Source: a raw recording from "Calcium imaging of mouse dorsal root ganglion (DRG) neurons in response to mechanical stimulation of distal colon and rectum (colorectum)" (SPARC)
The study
The collection was made to characterise how colorectal sensory neurons in thoracolumbar and lumbosacral DRG respond to mechanical stimuli and to osmotic and inflammatory chemicals, and where these neurons lie. Ganglia stay connected to the colorectum ex vivo, in 32-34°C Krebs solution.

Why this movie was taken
It is one recording of many, not chosen for what it shows, and may be uneventful. It shows the T12 DRG of mouse 20200825 (zymosan group). VGLUT2 sensory neurons express GCaMP6f, brighter when calcium rises. Stimulus, read from the file name: probably graded colorectal distension (15 to 60 mmHg); onset times are not recorded. Only a small share of a ganglion's neurons serve the colon. Left: widefield fluorescence, reduced in size. Right: same field, aligned, showing local rise over baseline relative to surroundings (black none, white 6%), lightly smoothed. The right panel hides field-wide changes; focus shifts, movement or debris can light it up, and rings or crescents during shifts are probably dust. 175 frames, one kept in 7, so brief events can be missed. No time stamps (complete recordings of this series last about 30-35 s); scale unknown.

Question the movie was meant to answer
Do any neurons in this ganglion change their calcium signal during the recording, and if so which, when and for how long?

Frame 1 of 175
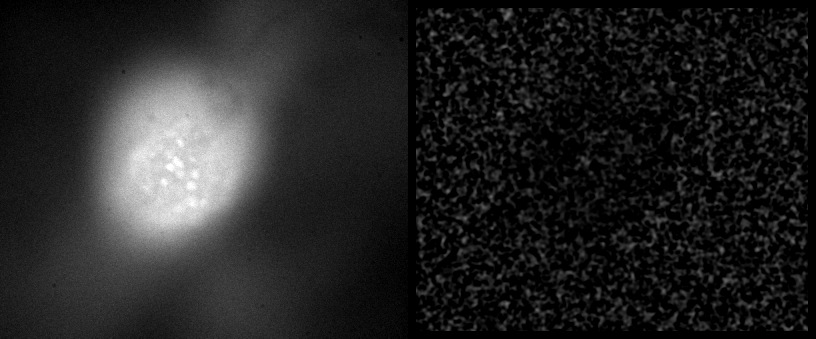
The T12 ganglion is a relay of sensory neuron cell bodies, each sending one axon branch out to the periphery and another into the spinal cord. Here it forms an oval mass, with dimmer tracts leaving opposite ends that are probably the spinal nerve and dorsal root. A few of its VGLUT2 neurons should end in the colorectal wall. When distension stretches those endings, mechanically gated channels depolarise them, spikes travel along the axon to the ganglion, and calcium enters the soma through voltage-gated channels, brightening GCaMP6f. The inflation series probably asks which somata are recruited, at what pressure, and whether they keep firing; zymosan, in other work, sensitises such afferents.

For now the ganglion appears to be at rest. A cluster of a dozen or so somata stands out from the diffuse glow of the tissue, but none of them shows a local rise: the difference map holds only fine noise, weaker over the ganglion than over the dim surroundings. Their steady brightness therefore does not mean they are firing. It could reflect strong GCaMP6f expression, a position near the focal plane, or raised resting calcium in stressed cells, and one frame cannot separate these. Only a soma-sized, lasting increase would indicate a response.

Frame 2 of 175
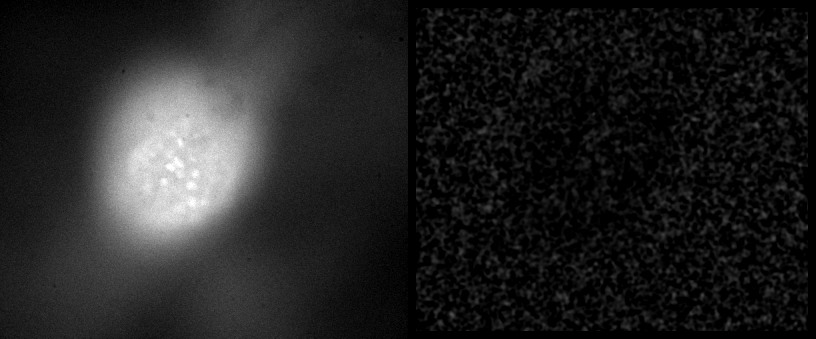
The ganglion stays at rest: none of its neurons changed its calcium signal over this interval, about a fifth of a second if the recording lasts the usual 30-35 s. The bright somata keep their places and brightness, and the difference map over them still holds only fine grain that rearranges from one frame to the next, with no soma-sized patch persisting.

That tells us little about the colon's afferents yet. Either distension has not begun, or the few colonic neurons here are not firing enough to lift somatic calcium above the noise. A single spike usually gives a small GCaMP6f rise that widefield haze could hide, whereas a train should sum into a rise that outlasts several of these frames. The steady brightness of the clustered somata still fits strong expression or a favourable focal position at least as well as activity.

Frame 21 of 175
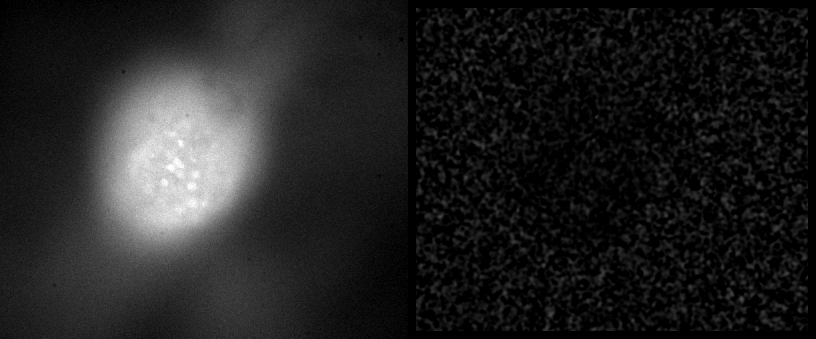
The ganglion's neurons remain quiet while the ganglion itself moves slightly: over about four seconds, if the recording has the usual length, no neuron shows a lasting calcium rise. The clustered somata keep their pattern and relative brightness, and the difference map over them stays at noise level. Around frames 8 and 9 the tissue shifts by less than a tenth of a cell body's width and stays there. A faint sliver beside a dark speck in the upper ganglion is much thinner than a soma and is probably tissue sliding beneath a fixed speck of dust.

Because the ganglion is still attached to the colon, such a shift could be a tug from the gut, perhaps as distension begins, or a change in bath flow; no pressure trace is available to say which.

This interval is more informative than the last. After a spike train, GCaMP6f in a large soma usually takes a second or more to decay, so strong, sustained firing in an in-focus neuron should have appeared in several of these frames. Zymosan-treated afferents can fire spontaneously in other work, but none here does so detectably. Sparse spikes or deeper, blurred cells could still be missed.

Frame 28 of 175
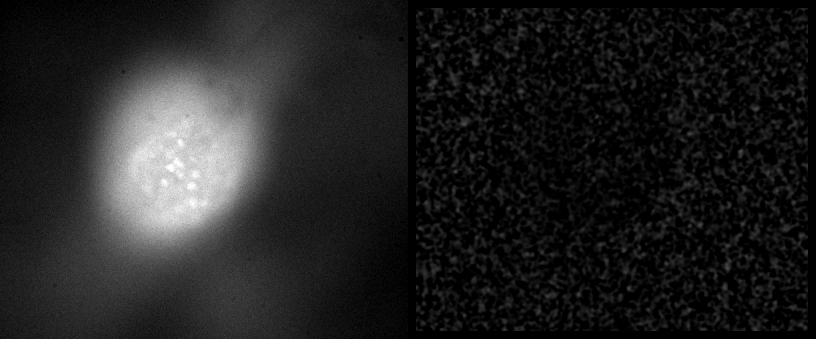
The ganglion's neurons stay quiet for roughly another 1.3 seconds, bringing the silent stretch to about five seconds if the recording has the usual length. None of the clustered somata brightens relative to its neighbours. The difference map over the ganglion holds only grain that reshuffles from frame to frame, and the largest fluctuations lie in the dim tissue outside it, where there are no visible cell bodies to respond.

This extends the baseline without showing whether the colon has been stretched yet. Even during distension, much of the ganglion would be expected to stay silent: in other work, colonic afferents reaching thoracolumbar ganglia through the splanchnic nerves are a small minority, and many need strong stretch to fire. Most of the bright cells probably serve skin, muscle or other viscera, so their silence says little about the colon.

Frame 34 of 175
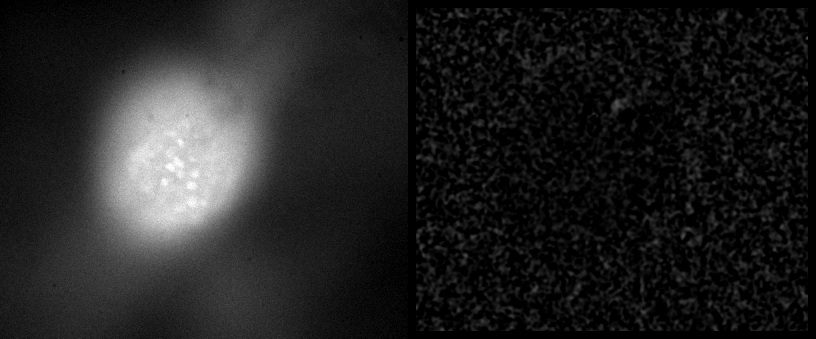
No neuron shows a convincing calcium rise here, but the ganglion is moving again. From about frame 31 it slides by several hundredths of a cell body's width, while the central somata keep their relative brightness. The one new feature is a faint patch on the ganglion's shoulder, beside the darker notch near one of the exiting tracts, hinted at one frame earlier and clearer now. A matching dimming lies on the other side of the patch, toward the notch, and weak, streaky increases run along parts of the ganglion's rim, where brightness falls steeply. Such a paired gain and loss is what sliding tissue produces. No distinct cell body is visible beneath the patch, so displacement explains it better than firing, though a deep, blurred neuron beginning to respond cannot be excluded.

Because the ganglion is still tethered to the colon through its nerves, inflation or a contraction of the gut wall could tug on it; bath flow could do the same. Any link to distension onset is a guess. A true response should grow into a soma-sized signal that stays with one cell and then decays over a second or more.

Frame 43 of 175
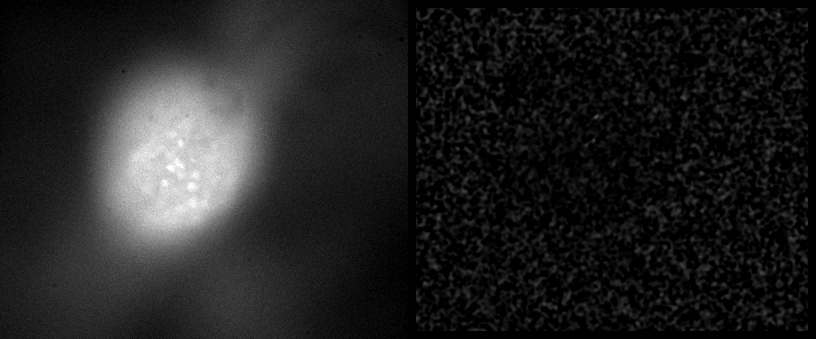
The shoulder patch fades and no neuron shows a lasting calcium rise. The patch is still present one frame after the last note, barely visible by frame 37 and gone by frame 39, about a second at the usual recording length; the weak streaks along the rim fade over the same stretch. The ganglion's slide peaks around frames 35 and 36, when the patch is strongest, then reverses, and at frames 40 and 41 the tissue steps the other way by about a tenth of a cell body's width. Patch and movement running together favours displacement. A short calcium transient in a deep neuron could also fade this fast, so it is unlikely rather than excluded.

The clustered somata stay steady. By frame 43 only thin slivers remain, one beside the dark speck seen before and one near the edge of an upper bright soma, again too narrow for a whole-cell response. If distension has begun, it has not yet driven detectable sustained firing here.

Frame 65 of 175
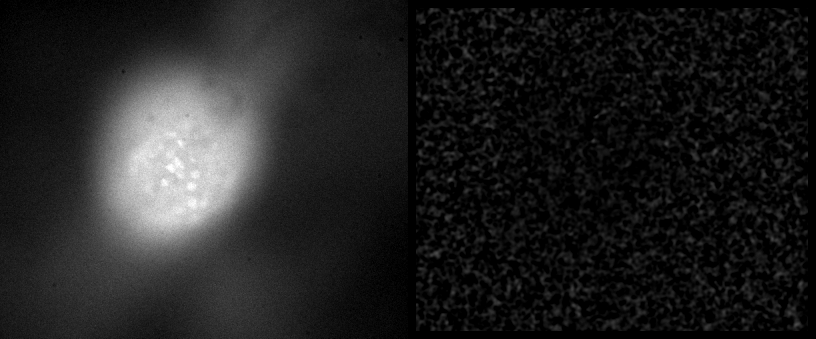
The ganglion's neurons stay silent for roughly another four seconds, so more than a third of the recording, about twelve seconds at the usual length, has passed without a neuron showing a lasting calcium rise. The clustered somata keep their relative brightness, and only the thin slivers near the upper somata flicker back. A small dimming between about frames 46 and 59 reaches the empty surroundings as well as the ganglion, so it reflects less light rather than falling calcium. The shoulder patch has not returned, so no neuron there is firing detectably or repeatedly, which fits a passing disturbance.

If the pressure has already begun to rise, low-threshold stretch-sensitive afferents should be recruited first, and none is evident here. Silence would still be plausible: in other work, many splanchnic colonic afferents end in the serosa or mesentery and respond to probing more readily than to stretch, for which their threshold is high (PMC6288476), and T12 holds only a few scattered neurons of the distal colon (PMC11263295). With the onset unknown, an unstimulated baseline fits equally well.

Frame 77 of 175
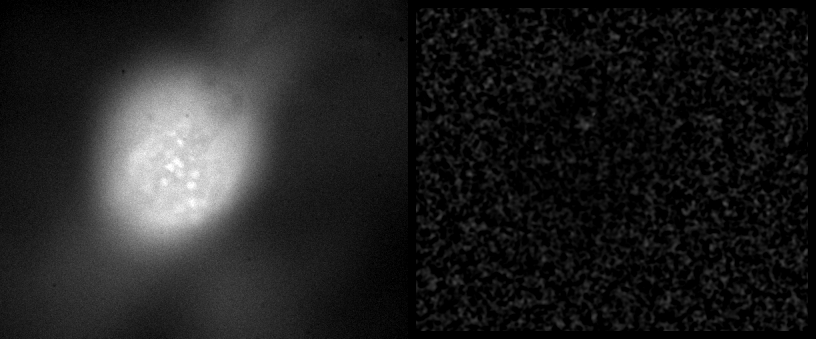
One neuron in the upper ganglion appears to be starting to raise its calcium, after about two more seconds of silence. A faint local rise, roughly soma-sized, appears just above the clustered somata, first hinted at around frames 74 and 75 and clearer in this frame. It is broader than the earlier slivers and stands out from the quiet map over the ganglion. The cell bodies below it keep their brightness, so there is no sign of wider recruitment.

A short spike train is probably opening voltage-gated calcium channels in a soma that is deep or weakly labelled, since no distinct cell can be picked out in the fluorescence itself. The ganglion did slide by nearly a tenth of a cell body's width between about frames 65 and 70, and faint increases along the shoulder and rim fit that slide. The tissue then held still while the patch grew, so movement explains the rim better than it explains this cell.

The order is suggestive: if the slide is the gut tugging on its nerves as pressure steps up, the neuron began to respond about a second later. That link is a guess without a pressure trace.

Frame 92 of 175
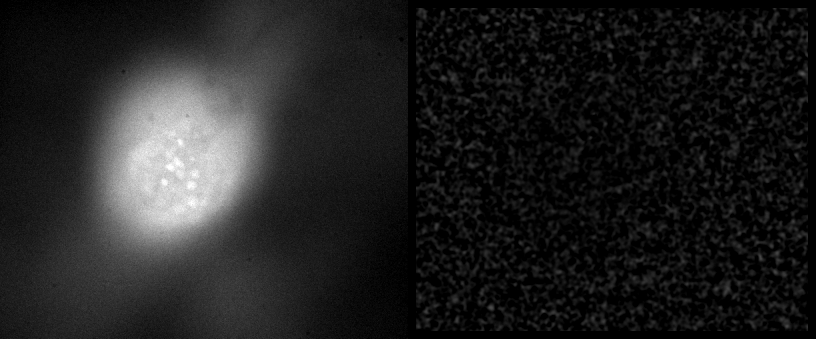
One neuron just above the clustered somata raised its calcium and has now largely cleared it. Its fluorescence climbed to about 2% above its surroundings by frames 79 to 81, sagged to roughly two thirds of that around frames 83 to 85, peaked again at frame 88, and fell to about a quarter of the peak by frame 92. It stayed above half its peak for nearly three seconds at the usual recording length. The rise fills an area the size of a cell body, stays in one place, and develops while the ganglion holds still, so firing is much the likelier cause. The nearby sliver beside the dark speck does not rise and fall with it.

The dip and recovery fit two spike bursts, the second refilling the soma with calcium before it had emptied. The fall from the second peak takes about half a second to halve, faster than the second or more usually expected of a large soma, but possible for a modest calcium load.

The other somata stayed steady. One isolated transient could be a colonic afferent answering stretch, since it follows the ganglion's slide by about a second, or spontaneous firing; without onset times, these cannot be separated.

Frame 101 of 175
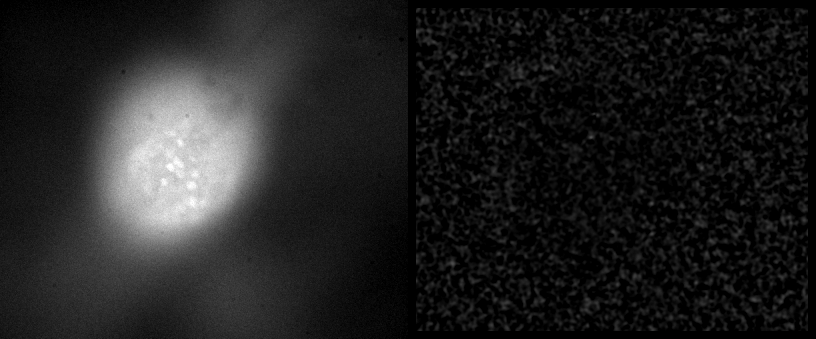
The neuron that fired above the clustered somata finishes clearing its calcium, and the ganglion is quiet again. A faint remnant lingers there, with a slight bump at frames 95 and 96 of less than half the earlier peak, and is gone by about frame 100. The remnant could be the tail of calcium being pumped out and taken up by stores, or a last few spikes. The clustered somata hold their relative brightness, and no other neuron shows a lasting rise over these 1.7 seconds or so at the usual recording length.

Slightly denser grain lies along the ganglion's upper and side margins, clearest by frame 101. It follows the steep edge of the tissue rather than any cell body, and the ganglion has not returned from its last slide, so the offset edge explains it better than firing.

If the colon is being held stretched, a slowly adapting afferent would be expected to keep firing and hold its calcium up. The return to baseline instead fits a discharge that adapts, a stretch that has ended, or spontaneous firing.

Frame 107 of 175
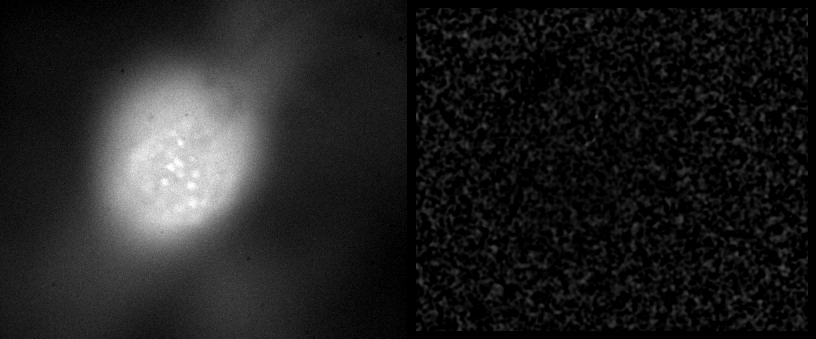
The ganglion's neurons stay quiet for about another 1.2 seconds at the usual recording length, but the ganglion itself moves. At frames 106 and 107 it slips back toward the position it held before its last slide, by up to about a tenth of a cell body's width. The denser grain along its upper and side margins disappears with that step, without settling on any cell body, which ties the grain to displacement and gives no evidence of recruitment. The clustered somata hold their relative brightness, and the neuron that fired earlier has not brightened again.

Two thin slivers become slightly clearer, one beside the dark speck and one along the edge of an upper bright soma. Calcium entering during a spike train should fill the whole cell body rather than light one edge, so the shift of the tissue is the likelier cause. The same step produces no soma-sized patch where the neuron fired, which further favours calcium, rather than movement, as the source of that earlier signal.

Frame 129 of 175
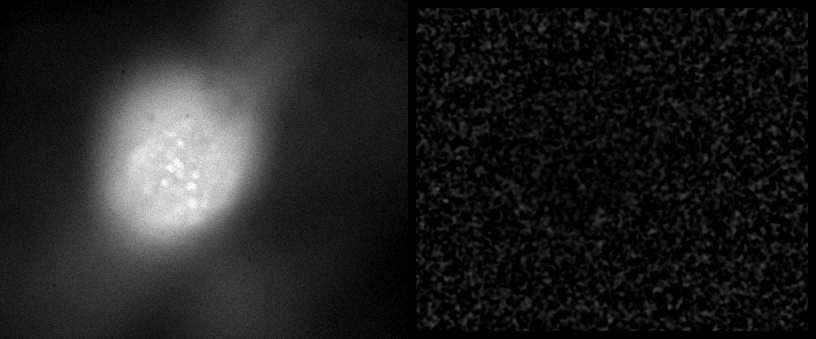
The ganglion shows no new transient for roughly another four seconds at the usual recording length, but one spot just below the lowest bright soma brightens slowly. The thin slivers near the upper somata fade back into the grain and the clustered somata keep their relative brightness. The spot is roughly the size of a cell body. It strengthens gradually across this interval and by frame 129 stands above the ordinary flicker, though it is still faint.

A creeping rise of this kind is unlike the quick climb and decay of a spike train. It could be a deep neuron slowly accumulating calcium during sparse firing or stress, a cell that bleaches less than its neighbours, or a slow change of focus. The ganglion held nearly still while it grew, so a sudden sideways slip is a poor explanation.

The neuron that fired earlier has now been silent for about six seconds. That is long enough for a soma to clear its calcium and respond again, so this cell is not bursting repeatedly at a detectable level.

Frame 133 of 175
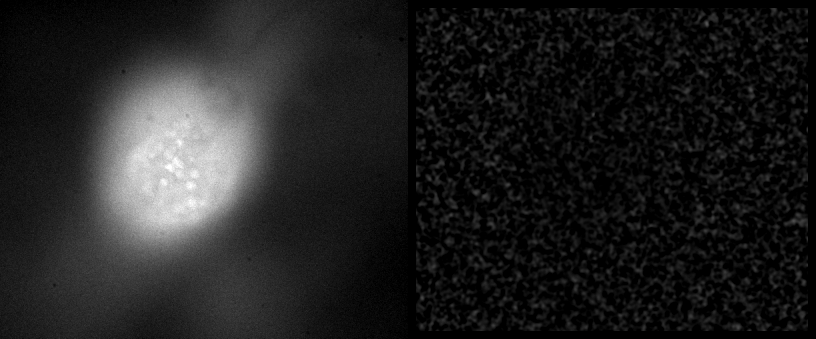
The ganglion begins to move again, and its neurons show no new calcium transient over this interval, about 0.8 seconds at the usual recording length. From about frame 132 the tissue starts to slide, while the clustered somata hold their relative brightness and the cell that fired earlier stays silent.

The spot below the lowest bright soma dims but does not vanish: its brightness averaged over these frames is still above where it stood earlier in the recording. A large soma that had just fired a train should not clear its calcium this fast, so the dip is probably noise riding on a slow rise rather than the end of a response.

As before, the slide could be the gut tugging on the attached nerves, perhaps as pressure changes, or a change in bath flow. It recruits no T12 neuron within these frames.

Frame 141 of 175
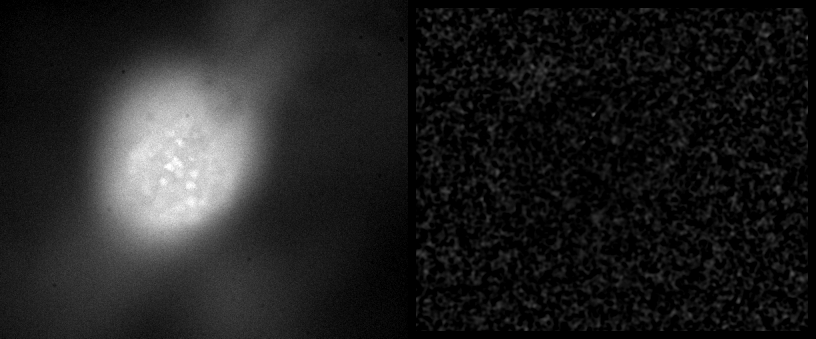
The ganglion completes its slide, by about a seventh of a cell body's width, and none of its neurons shows a new calcium transient over roughly another 1.5 seconds at the usual recording length. A faint, diffuse increase gathers along the upper margin from about frame 137 and is broader by frames 140 and 141. It is wider than a single cell body, lies where the tissue's brightness falls steeply, and grows as the tissue slides, so displacement explains it better than firing. The slivers beside the dark speck sharpen for the same reason.

The soma-sized spot below the lowest bright somata is present from about frame 137 to 141, at about the strength it had reached before the slide. Because it keeps its place and strength as the tissue moves, it is probably a real property of that cell or a slow focus change rather than a moving edge. A second faint spot appears beside the upper somata only at frame 141, too briefly to judge.

The clustered somata keep their relative brightness, so nothing yet indicates distension-driven recruitment.

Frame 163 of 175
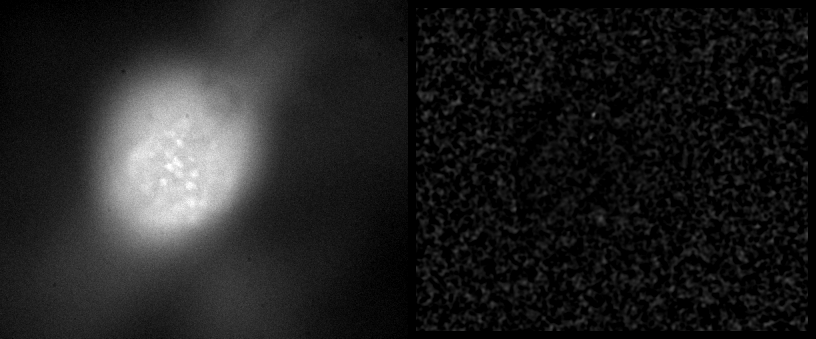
One spot just below the lowest bright somata, roughly the size of a cell body, stays slightly brighter than its surroundings over about four seconds at the usual recording length. It holds to about frame 149, weakens around frames 150 to 154 and recovers by frames 157 to 163, each change being close to the noise. A large soma should not empty and refill its calcium within a fraction of a second, so the flicker is better read as noise on a slow, lasting rise than as repeated bursts.

The cause is open. Sparse firing or stress could slowly load a deep cell with calcium, but less bleaching than in its neighbours or a gradual focus change would look the same. A slight dimming around frames 152 to 156 reaches the empty surroundings too, so it is a change of light, not of calcium.

The spot beside the upper somata is gone within two frames. The upper margin's increase weakens only a little, as expected while the ganglion remains displaced. The clustered somata stay steady, so wider recruitment by distension remains unseen.

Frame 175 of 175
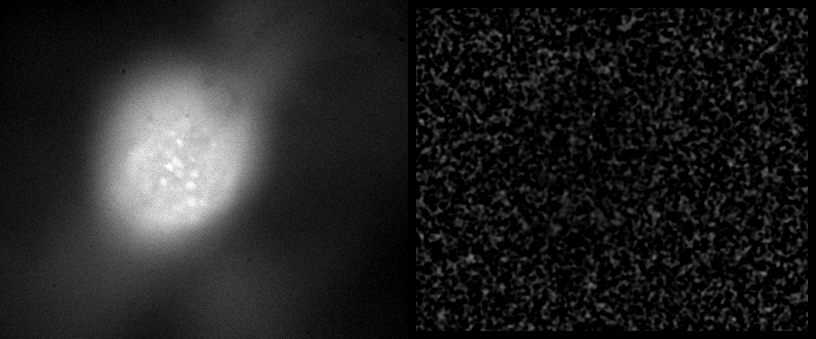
The ganglion ends the recording with no new transient: over roughly 2.2 more seconds at the usual recording length, no neuron shows a fresh rise and decay. The spot below the lowest bright somata is at its strongest of the whole movie, around frames 165 to 174, about 1.5% brighter against its surroundings than in the first seconds. It has climbed over most of the recording, passing through each slide of the ganglion without a jump. That rules against sideways movement but leaves slow calcium loading, uneven bleaching or a gradual focus change. The coarser grain at frame 175 covers the empty surroundings too, so it is noise.

Across the movie, the one neuron that probably fired is the cell above the clustered somata, between about frames 74 and 97. If distension was delivered, it recruited no group of T12 neurons. That fits sparse colonic innervation here: in mouse tracing only a few scattered neurons of the distal colon lie at T10 to T12 (PMC11263295). It cannot show that other colonic afferents were silent or unaffected by zymosan.

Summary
The T12 ganglion houses sensory neurons whose peripheral axons reach skin, muscle and viscera, a few the colon. Stretch should open mechanically gated channels in colonic endings; the resulting spikes would admit calcium into the soma and brighten GCaMP6f. Over about 30-35 s, assuming the usual length, one neuron probably fired and the rest stayed quiet. A dozen or so bright somata kept their relative brightness from frame 1 to 175.

The neuron just above the clustered somata rose from about frame 74, peaked near 80 and again at 88, and was back at baseline by about 98-100 (about 14-19 s). A soma-sized spot below the lowest bright somata crept upward through most of the movie without any clear transient. The ganglion itself slid several times, by roughly a tenth of a cell body's width, near frames 8-9, 31-41, 65-70, 106-108 and 131-137. The shoulder patch at 33-37 and the upper-margin brightening around 137-141 go with these slides. No group of neurons was recruited.

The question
Yes, probably one. The cell just above the clustered somata brightened by about 2% against its surroundings and stayed above half its peak for nearly three seconds, with two peaks. Its size, fixed place and gradual course, while the ganglion held still, make calcium entry much likelier than movement. A second site, below the lowest bright somata, gained about 1.5% slowly, clearest from about frame 115 and still high at the end; slow calcium loading, uneven bleaching and focus drift cannot be separated. Frame 34's shoulder patch is probably displacement. Sparse spikes, deep cells and field-wide changes could be missed, and without onset times the response cannot be firmly tied to distension.

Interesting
1. The responding neuron began about a second after the ganglion slid at frames 65-70. Another recording of this ganglion, probably at a different depth, slides at nearly the same frames, and a cell there also brightens over about frames 70-107. The slides may therefore mark pressure steps tugging the nerves, and the cells may answer one of the higher steps; in related work each step lasts 5 s (PMC6513768). Confidence is low to moderate. Logging pressure, repeating the distension, and relaxing the gut with nifedipine would test it.

2. The neuron's two peaks suggest two spike bursts, the second arriving before calcium had cleared. They could be a stretch response or spontaneous discharge, perhaps promoted by zymosan. Recording at full frame rate, and blocking spikes with tetrodotoxin plus a Nav1.8 blocker, would test it.

3. The cell below the cluster brightens over tens of seconds, too slowly for a single spike train, and does so across every slide. It may be loading calcium through sparse firing or stress, or may simply bleach less than its neighbours. I am confident of the slow rise, not the cause. Focal stacks, a ratiometric calcium dye and an unstimulated recording would separate these.

